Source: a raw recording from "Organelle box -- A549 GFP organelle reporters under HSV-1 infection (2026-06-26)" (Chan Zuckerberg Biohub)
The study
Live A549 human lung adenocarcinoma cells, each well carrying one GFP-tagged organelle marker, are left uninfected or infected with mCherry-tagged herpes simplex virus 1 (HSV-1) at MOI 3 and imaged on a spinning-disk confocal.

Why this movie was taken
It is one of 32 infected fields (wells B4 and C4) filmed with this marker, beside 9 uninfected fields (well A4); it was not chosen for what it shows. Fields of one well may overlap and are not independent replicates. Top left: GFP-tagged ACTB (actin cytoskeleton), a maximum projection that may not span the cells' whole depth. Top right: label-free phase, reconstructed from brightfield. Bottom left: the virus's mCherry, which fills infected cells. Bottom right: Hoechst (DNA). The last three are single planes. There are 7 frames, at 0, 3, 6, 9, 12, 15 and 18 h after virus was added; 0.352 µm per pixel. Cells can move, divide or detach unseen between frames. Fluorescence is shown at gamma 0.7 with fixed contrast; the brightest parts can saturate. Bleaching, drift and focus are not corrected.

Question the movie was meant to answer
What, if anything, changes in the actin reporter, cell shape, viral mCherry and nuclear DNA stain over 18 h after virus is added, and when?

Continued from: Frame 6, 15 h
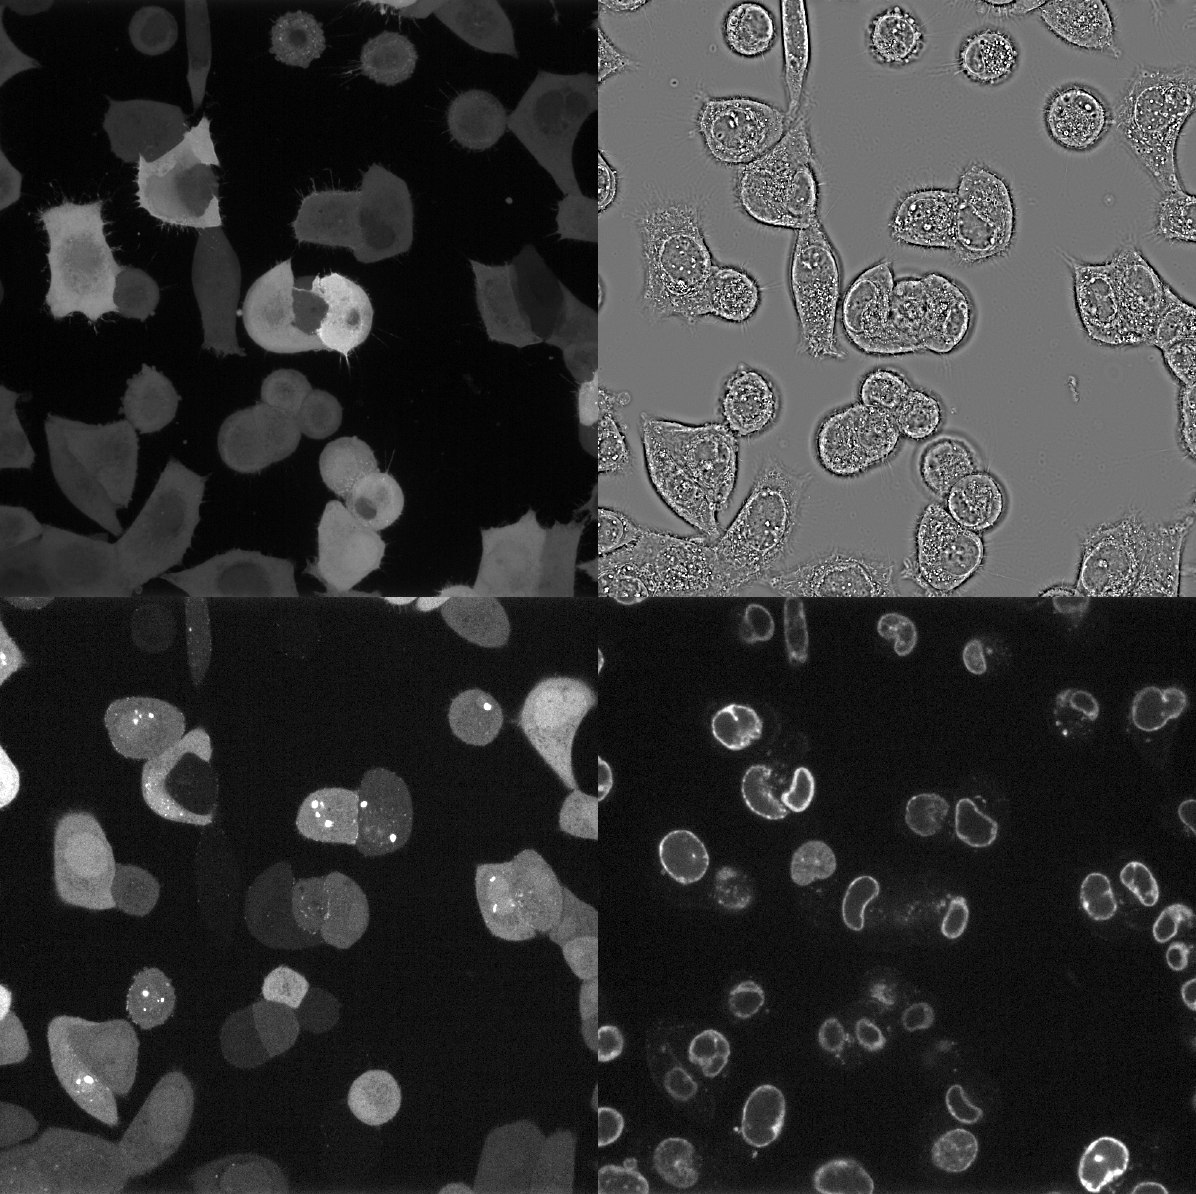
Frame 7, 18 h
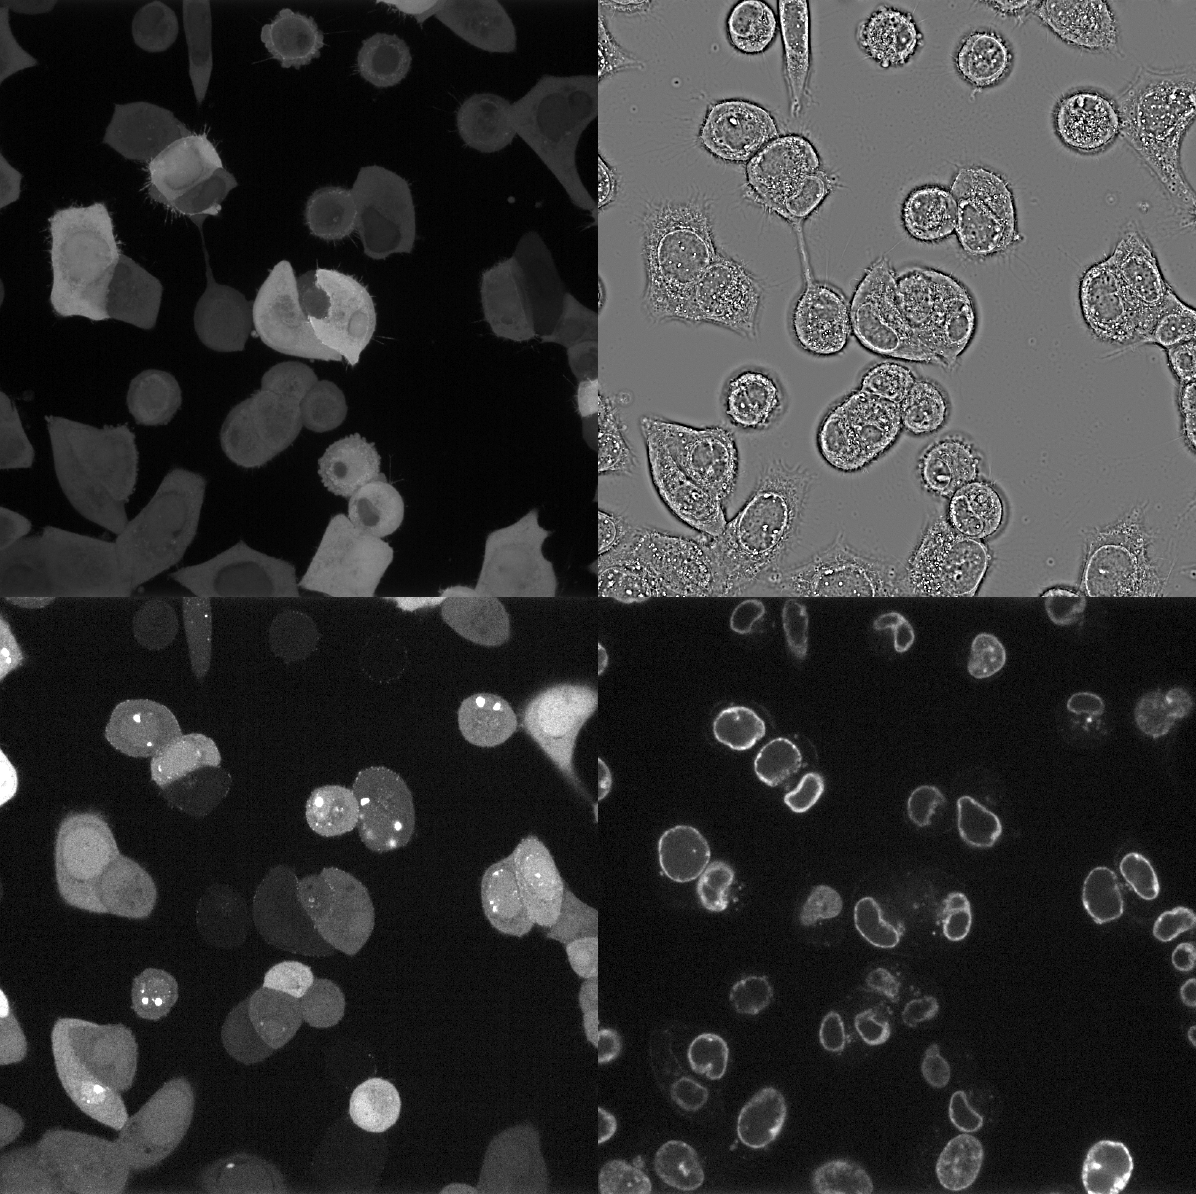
HSV-1 expression now rises mainly in latecomers, while early cells level off. mCherry roughly doubles in the cell wedged into the right-hand cluster but barely changes in the spread left cell or the central trio; bleaching could hide a slow rise.

Shape still moves both ways. The round partner of the spread left cell has become an angular sheet as its mCherry strengthened and a Hoechst rim became clear, so some cells can rebuild adhesions while expressing viral genes. Conversely, the spiky upper-left cell has collapsed to a compact body less than half its 15 h extent. The nearly negative cell below it has rounded, leaving a long GFP-ACTB-containing tether; it is now faintly mCherry-positive but keeps textured chromatin. The left cell of the upper-central pair has also rounded, while the angular lower-centre cell, still almost negative, has broadened.

Actin no longer appears excluded from some nuclei. The left cell has stayed spread since 9 h, yet its nucleus has gone from about half as bright as the cytoplasm in GFP-ACTB at 12 h to nearly equal. Rounding cannot explain this; altered nuclear transport, a leaky envelope or nuclear swelling might.

Fine mCherry specks outline more cells, including a round one at the top with almost no interior signal, possibly released virus or debris stuck to the surface.

Chromatin margination persists without uniform nuclear collapse, and most cells followed remain intact, so widespread lysis is not evident by 18 h.

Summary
A549 cells hold their flat shape through adhesion and an actin cortex, while HSV-1 is known to replicate in the nucleus and displace host chromatin. At 0 h the cells are spread, their chromatin is textured and mCherry is at background. By 3 h many have contracted, leaving GFP-ACTB-marked retraction fibres and surface knobs, but only one shows detectable mCherry. Cell cover falls from about 79% of the field at 0 h to 37% at 9 h, then holds. Viral expression becomes clear in several cells at 6 h and recruits more through 18 h, very unevenly, with early cells levelling off after 15 h. Hoechst rims around dim interiors appear in two or three nuclei at 3 h, in about a third by 9 h and in nearly two-thirds by 12 h, consistent with expanding replication compartments, which are not labelled here. Individual cells respread from 6 h onward, and some round up again. Bright actin puncta largely vanish, and nuclei lose their dark appearance in GFP-ACTB. Most followed cells remain intact at 18 h, so viral expression and nuclear remodelling proceed without widespread lysis.

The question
Largely answered for sequence: actin retraction and rounding by 3 h, mCherry in several cells by 6 h, chromatin margination starting at 3 h and predominant by 12 h. Three uninfected fields from the neighbouring well show the contrast: their cover roughly doubles over 18 h, several show mitotic figures, mCherry stays at background, no nucleus becomes rimmed and nuclei stay dark in GFP-ACTB. Two other infected fields follow the sequence seen here. Retraction therefore goes with virus addition rather than imaging or culture alone. What triggers it is less certain: it precedes visible mCherry and affects nearly negative cells, so entry, early viral proteins and other inoculum components are not separated. GFP-ACTB reports reshaping of the cell surface; its overall dimming cannot be assigned to actin loss because bleaching and thickness also matter. Three-hour gaps hide intermediate steps.

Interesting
1. Rounding is reversible, and so is recovery. The left cell shrinks from about 1,430 to 400 µm² by 6 h, then holds at 700–800 µm² from 9 h as mCherry rises. The spiky upper-left cell shrinks by 3 h, regains its area by 9 h and collapses again by 18 h. Cells may rebuild adhesions despite viral expression. The reversals are clear, their cause is not. UV-inactivated virus and mock inoculum at shorter intervals, with an adhesion marker, would help.

2. Chromatin margination does not track mCherry level. The spiky cell's nucleus is rimmed at 3 h before any mCherry, and at 15–18 h the left cell of the central cluster and the dim neighbour of the spiky cell have strong rims but weak mCherry. Replication may outpace reporter accumulation, or compression may contribute. I am moderately confident; staining ICP8 with viral-genome FISH in confocal stacks would test it.

3. Nuclear exclusion of the actin reporter fades. The median nuclear-to-cytoplasmic GFP-ACTB ratio rises from about 0.6 to 0.9 here but stays near 0.5–0.6 in uninfected fields. Rounding explains part, since cytoplasm is projected over the nucleus, but the left cell changes while flat. Whether HSV-1 builds nuclear actin filaments is disputed (PMC5850386), and no filaments are resolved here. Single-plane stacks with a nuclear-actin probe and an envelope-leak reporter would separate transport, leakage and thickness. That cell's nucleus is also brighter in mCherry by 12 h, whereas others carry large mCherry foci.

